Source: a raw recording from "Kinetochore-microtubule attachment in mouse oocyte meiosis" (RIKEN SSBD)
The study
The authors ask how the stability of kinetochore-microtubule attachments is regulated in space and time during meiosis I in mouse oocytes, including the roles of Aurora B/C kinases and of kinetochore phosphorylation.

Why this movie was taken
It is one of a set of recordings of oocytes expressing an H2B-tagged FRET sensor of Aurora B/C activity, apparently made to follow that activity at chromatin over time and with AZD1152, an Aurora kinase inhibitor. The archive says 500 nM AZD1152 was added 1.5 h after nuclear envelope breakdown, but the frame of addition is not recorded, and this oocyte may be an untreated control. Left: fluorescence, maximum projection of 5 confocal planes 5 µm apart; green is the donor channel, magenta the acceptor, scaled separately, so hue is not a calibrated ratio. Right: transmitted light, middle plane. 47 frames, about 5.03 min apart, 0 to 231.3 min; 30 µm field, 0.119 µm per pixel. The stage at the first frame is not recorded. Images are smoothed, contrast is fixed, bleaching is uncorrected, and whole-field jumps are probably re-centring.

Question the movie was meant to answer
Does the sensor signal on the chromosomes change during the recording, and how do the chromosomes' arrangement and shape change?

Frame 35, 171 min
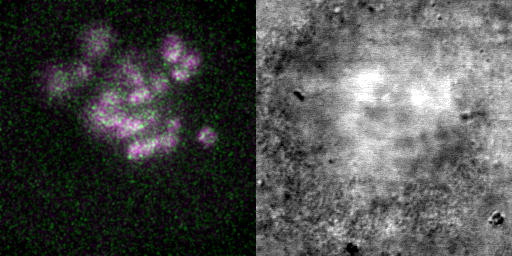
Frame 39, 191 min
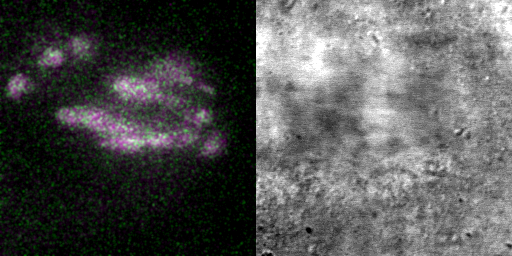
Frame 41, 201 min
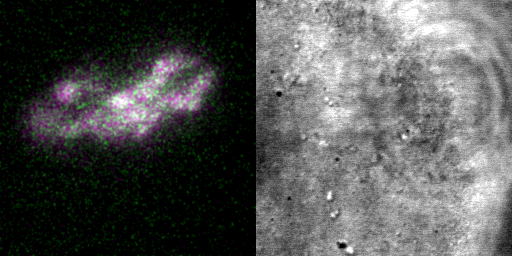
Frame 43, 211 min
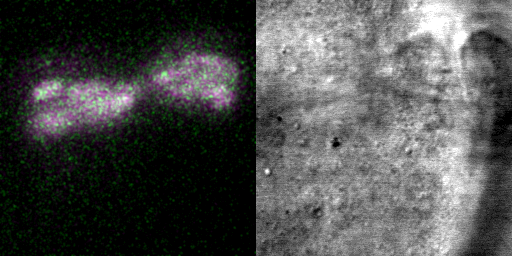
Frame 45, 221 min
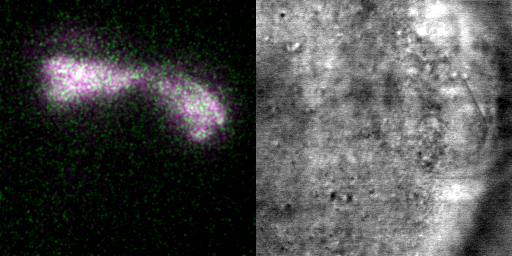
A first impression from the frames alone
Oocyte appears to leave meiosis I early, without a convincing metaphase plate. Seen: at 181 min the bivalents are still a loose loop with outliers at both ends. By 201 min they form an oblique belt, and by 211 min a two-lobed body next to a deformed cortex. No compact plate perpendicular to that axis appears. Established: mouse oocytes usually need roughly 6-11 h from nuclear envelope breakdown to anaphase I, and spend much of that time with chromosomes near the equator. Inference: the ring at 0 min looks like early prometaphase, so exit about 3.4 h later seems early, as expected if the spindle checkpoint were bypassed, for example by Aurora B/C inhibition. Treatment and starting stage are not recorded. A twisted plate seen at a changing angle is the main alternative.

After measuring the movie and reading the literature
Egg cell stretches chromosomes without lining them up
In this one mouse egg cell the chromosomes go from a loose group to a stretched two-lobed body without a visible flat plate in the projected images; the clearest version is seen in 2 of 4 movies, and it resembles what is already described for Aurora kinase inhibitors, although the treatment of these cells is not recorded.

In a normal first meiotic division the paired chromosomes gather into a plate across the spindle before anaphase pulls them apart. The first reader thought that oocyte L19 skipped this and left meiosis I early. The tests that would prove it cannot be run here: the drug treatment, the time of nuclear envelope breakdown, an untreated control and a checkpoint reporter are all missing.

The shape sequence itself is real. At 171-181 min the bivalents are a loose group with outliers. By 201 min they form one belt, 19 by 7.7 um, and by 211 min a body 30 um long with two lobes. The belt lengthens along its own direction, at 3-15 degrees throughout 196-216 min, whatever channel or threshold is used. A plate seen edge-on would instead switch by 90 degrees. Projection limits this: a simulated plate seen face-on, tilting while it separates, shows no switch either. The narrow belt and the late outliers make a hidden plate less likely, but five planes 5 um apart cannot exclude it.

Across the set, 4 of 4 oocytes elongate between 166 and 206 min, but only 2 of 4, L19 and L20, do so without a plate-like axis switch. L26 goes against, turning from about 60 to 8 degrees, and L25 forms a bar that may be a brief plate. Two of four fail to keep chromatin apart: L25 shrinks to one mass, and L20's masses return together after an oversized polar body begins. L19's neck refills in its last frame, by collapse or rotation.

The best explanation, at about 70%, is Aurora B/C inhibition. The archive names AZD1152 for this set, and PMC3937256 describes misalignment, failed cytokinesis, polar body retraction and checkpoint bypass under such inhibitors. That is inference for these cells. The sensor ratio has no step that would mark the drug and rises late, which is unexplained. PMC3937256 also reports arrest or delay when Aurora C alone is impaired. How early exit was is unknown: it was about 3.4 h into the recording, perhaps 5 h after breakdown, against about 8 h in a published control.

The source paper could not be opened. The biology is ordinary and already in print. An untreated movie from the same day, with a known breakdown time and closely spaced planes, would settle what remains.

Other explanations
1. An ordinary plate hidden by tilt, rotation and 5 um z-steps, treated or not: about 20%. For: simulation shows that a face-on plate tilting as it separates gives no axis dip; the L26 turn; possible bar in L25. Against: outliers until 10-15 min before the single belt in L19, and a 7.7 um wide belt before any neck.
2. Failure from sensor over-expression, light damage or poor health without drug: about 7%. For: no control. Against: such damage more often delays or arrests (established knowledge).
3. Spindle elongation or compaction at the cortex without anaphase: about 3%. For: L19 shortens again in its last frame, L25 never splits. Against: neck, cortical deformation and, in L20, a large protrusion.
Timing: if recording began near the 1.5 h drug addition, L19's exit was about 5 h after breakdown, not 3.4 h. A published control extrudes at about 8 h, but strain and stage differ, so how early is unknown.

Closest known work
Nearest: PMC3937256 (opened). Same: mouse oocytes in meiosis I; Aurora B inhibitors ZM447439 and AZD1152 give misaligned chromosomes, cytokinesis failure and retracted polar bodies; blocking both B and C, or high ZM447439, bypasses the checkpoint. Differs: no H2B FRET movie and no projected shape analysis. Nothing of biological substance is left as new here.
PMC4534787 (opened): review; Aurora B and C loss gives misalignment, premature segregation and failed cytokinesis, partly reproduced by AZD1152.
PMC4614028 (opened): premature polar body extrusion under ZM447439; control extrusion 8 h 05 min, 6 h 58 min after Zwint-1 knockdown.
PMC8590096 (opened): Aurora B loss in older females weakens the checkpoint, some oocytes 1-2 h early.
PMC5733479 (opened): review; checkpoint-kinase loss accelerates meiosis I.
PMC7253481 (opened): Ndc80 deletion gives aberrant anaphase; different cause.
PMC12056248, PMC7363986, PMC8102010 (opened): background.

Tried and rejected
Dating drug addition from donor/acceptor ratio: no step in any of 4 movies; gamma, smoothing and bleaching uncorrected. Focus or drift as the cause of the two lobes: rejected for frames 39-45, signal flat and cortex changes in transmitted light. Threshold or channel choice: rejected, axis stable. Using the axis test as proof that no plate existed: withdrawn, because a face-on plate that tilts while separating passes it. Claiming that all four movies lack a plate: withdrawn, L26 goes against and L25 is uninformative. Finding a control among the other movies: none recognisable. Locating the source paper: not returned.

